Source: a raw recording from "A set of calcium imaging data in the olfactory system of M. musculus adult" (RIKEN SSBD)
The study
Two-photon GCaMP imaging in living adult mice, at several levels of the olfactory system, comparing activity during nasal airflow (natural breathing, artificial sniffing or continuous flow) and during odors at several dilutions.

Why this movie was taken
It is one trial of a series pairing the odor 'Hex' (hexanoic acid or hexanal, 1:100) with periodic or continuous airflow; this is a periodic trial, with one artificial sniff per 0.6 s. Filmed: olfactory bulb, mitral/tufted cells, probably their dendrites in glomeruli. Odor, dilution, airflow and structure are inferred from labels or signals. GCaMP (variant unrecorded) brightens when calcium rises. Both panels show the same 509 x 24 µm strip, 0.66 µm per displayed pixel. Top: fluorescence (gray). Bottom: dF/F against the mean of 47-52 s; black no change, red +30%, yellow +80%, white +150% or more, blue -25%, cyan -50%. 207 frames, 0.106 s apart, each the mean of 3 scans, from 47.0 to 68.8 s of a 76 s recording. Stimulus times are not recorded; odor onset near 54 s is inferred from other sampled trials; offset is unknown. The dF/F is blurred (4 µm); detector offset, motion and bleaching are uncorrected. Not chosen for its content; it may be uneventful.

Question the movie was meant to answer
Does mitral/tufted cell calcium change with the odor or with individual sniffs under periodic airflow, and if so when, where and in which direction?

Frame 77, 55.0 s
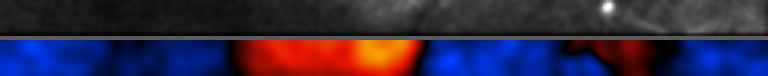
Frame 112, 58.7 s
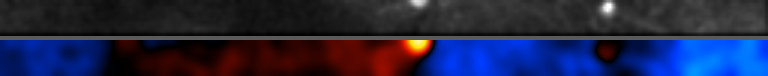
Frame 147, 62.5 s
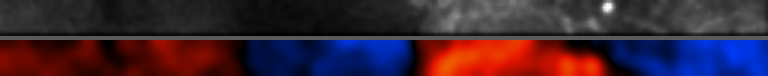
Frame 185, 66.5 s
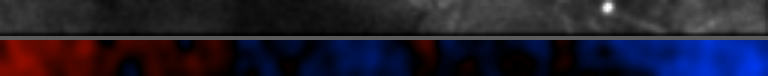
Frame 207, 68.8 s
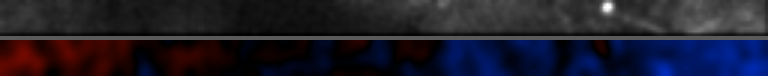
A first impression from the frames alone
The post-odor undershoot lasts about 3 s as a plateau and ends almost in a step. Seen: the kymograph line through this territory turns uniformly low just after the last burst. It stays at roughly the same depth, with almost no sniff stripes, until about 63.7 s, then returns to near reference within one or two frames. Weak airflow stripes reappear afterwards. A calcium-extrusion tail, a decaying afterhyperpolarization or indicator kinetics would be expected to relax gradually. A flat floor with an abrupt release looks more like a held inhibitory state (for example prolonged periglomerular or external tufted network activity) or a stimulus event such as a valve change. Inference: slow hemodynamic absorption over the glomerulus that had been active is an alternative, but it should also end smoothly. The companion trials are recorded as showing the undershoot; whether they share the step-like end is not stated.

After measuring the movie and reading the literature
Post-odor dip is real but fades gradually
After the odor ends, one strongly driven patch of the mouse olfactory bulb dims in all four trials and, in the two trials with sniffs, nearly stops following them, then recovers gradually over several seconds; the sudden release seen by the first reader was one returning sniff pulse.

What could not be tested comes first: no sensory-terminal signal, blocker, reference dye or valve log exists here, so the cause is inferred.

A stretch of olfactory bulb neuropil about 106 µm long, strongly excited by each of ten odor-linked pulses, dips below its resting brightness when the odor ends. The dip is real: 4 of 4 trials and 60 of 60 trial-by-block tests, with minima of -14 to -17 % in the part holding the kymograph line. Spot stability, absence of repeated frames and opposite behaviour of adjacent tissue argue against artefact.

The central claim, a 3 s plateau released in a step at 63.7 s, fails. At the sampled line the trace jumps from -15 to -1 %, then falls to -13 % within two frames: one sniff crest. Crests climb over several sniffs while troughs stay near -15 % until about 63.6 s and then rise slowly. The flat part lasts about 1-2 s. Step models lose in 4 of 4 trials and 58 of 60 blocks. Recovery takes about 3-5 s in the periodic trials and appears slower, though poorly bounded, with continuous flow. An injected step was recovered as about 0.1 s. Against this reading, half recovery falls near 64 s in three of four trials, and a 2-3 % inflection near there is preferred in three of four, without beating correlated noise. A small step is not excluded; a large one is.

What survives: in 2 of 2 periodic trials the territory's sniff response falls to 20-27 % of baseline, below every equal-length baseline window, while two neighbours on the right stay at or close to theirs; one of them, in one trial, dips marginally below its range. A 15 % absorption shadow should not erase most of the modulation, so lost activity is likely (inference), although indicator nonlinearity could exaggerate it.

The simplest account is adapted sensory input recovering over seconds. The nearest paper opened, PMC4585128, supports peripheral adaptation after 30 s of odor with recovery over minutes; PMC8059884 links calcium suppression to lost glutamate. Left as possibly new is the linked dip and lost airflow response over seconds. Fading bulbar inhibition or an afterhyperpolarization remains possible: territory B dips equally in 4 of 4 trials but recovers within about a second and overshoots.

The likely source paper was not available, so whether it plots these traces is unknown, and the literature search was limited. All trials come from one field and one odor, probably one mouse. The dip is ordinary in shape; its territory-specific timing and linked loss of airflow response are worth keeping.

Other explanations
1. Held inhibitory state with abrupt release (first reader), 3 %. For: 1-2 s flat floor; a nonsignificant 2-3 % inflection near 63.9 s in 3 of 4 trials. Against: steps lose in 4 of 4 trials and 58 of 60 blocks; injected steps are recovered as steps.

2. Gradually decaying bulbar inhibition (periglomerular, GABA-B, lateral), about 27 %. For: explains different recovery in A and B and reduced sniff responses. Against: not measured; PMC8059884 finds most calcium suppression accompanied by reduced glutamate.

3. Intrinsic afterhyperpolarization or calcium-activated conductance, about 14 %. For: follows strong activity. Against: seconds is long; not testable here.

4. Hemodynamic absorption as main cause, about 5 %. For: slow, local. Against: roughly 15 % dimming cannot by multiplication remove 73-80 % of the sniff modulation (inference). No reference dye, so a contribution is not excluded.

5. Valve or airflow event at 63.7 s, about 2 %. Against: no reliable common step elsewhere, sniff rhythm continues in C and E. No valve log.

6. Motion, focus, bleaching or display artefact, about 4 %. Against: stable spot, opposite signs in adjacent areas, four trials alike. Detector offset makes percentages not absolute.

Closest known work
NEAREST, PMC4585128 (opened, passages): mitral/tufted and juxtaglomerular GCaMP2; 30 s of odor reduces later odor responses while nerve stimulation still works, so adaptation is peripheral. Same: reduced drive after strong odor. Differs: 30 s odor, minutes of recovery, odor tests. Left as possibly new here: the linked dip and loss of airflow-locked response after about 6 s of odor, recovering in seconds, in one territory (2 periodic trials).

PMC8059884 (opened, passages): suppressive mitral/tufted calcium nearly always accompanies reduced glutamate. Differs: window is the odor period plus 500 ms.

PMC3578271 (opened, passages): juxtaglomerular ON, OFF and inhibited cells, some with rebound. Differs: cell bodies, quick recovery.

PMC13116878 (opened, passages): basal glomerular activity depends on airflow-evoked and spontaneous sensory firing. Differs: no post-odor dip in the passages read.

PMC7378796 (opened, passages): sniff locking in terminals and mitral/tufted cells. Differs: no post-odor loss in the passages read.

PMC3610170 (opened, passages): sniff-by-sniff habituation during odor.

PMC4672005 (opened, passages): adaptation of mitral/tufted responses.

Patterson 2013, PMC3761593 (not openable): 'odor afterimage' in title only.

PMC4463813 (not opened; abstract): mitral afterhyperpolarization.

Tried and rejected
Step versus ramp, exponential, logistic: step rejected in 4 of 4 and 58 of 60 blocks. Injected-step control passed. Small common step near 63.9 s sought in six regions: not above an AR(1) null. In 28P the added-step model picked -5.4 % at 65.87 s, opposite in sign; this location in the periodic average gave p 0.17. Smooth fits leave residual autocorrelation of about 0.1-0.4 in A2, so BIC differences are somewhat overstated. Unbounded logistic was degenerate in continuous trials, refitted with bounds. Logistic fits to B hit a bound in three of four trials, so B's timing is approximate.

COULD PROCESSING HAVE PRODUCED IT? Averaging 3 scans (0.106 s) and the 4 µm blur are too short and small to make a seconds-long dip or hide a several-percent step for longer than a frame or two. Uncorrected detector offset shrinks percentages and could create the depth gradient along A, but not the recovery shape. My regional averaging is not the cause: single blocks agree. The excerpt ends at 68.8 s, so the final level, hence 10-90 % times in continuous trials, is uncertain. The original single-line kymograph view did help produce the apparent step. Bleaching cannot make a dip that recovers.

Three last searches were refused by quota; hemodynamic and offset-suppression literature is under-searched.

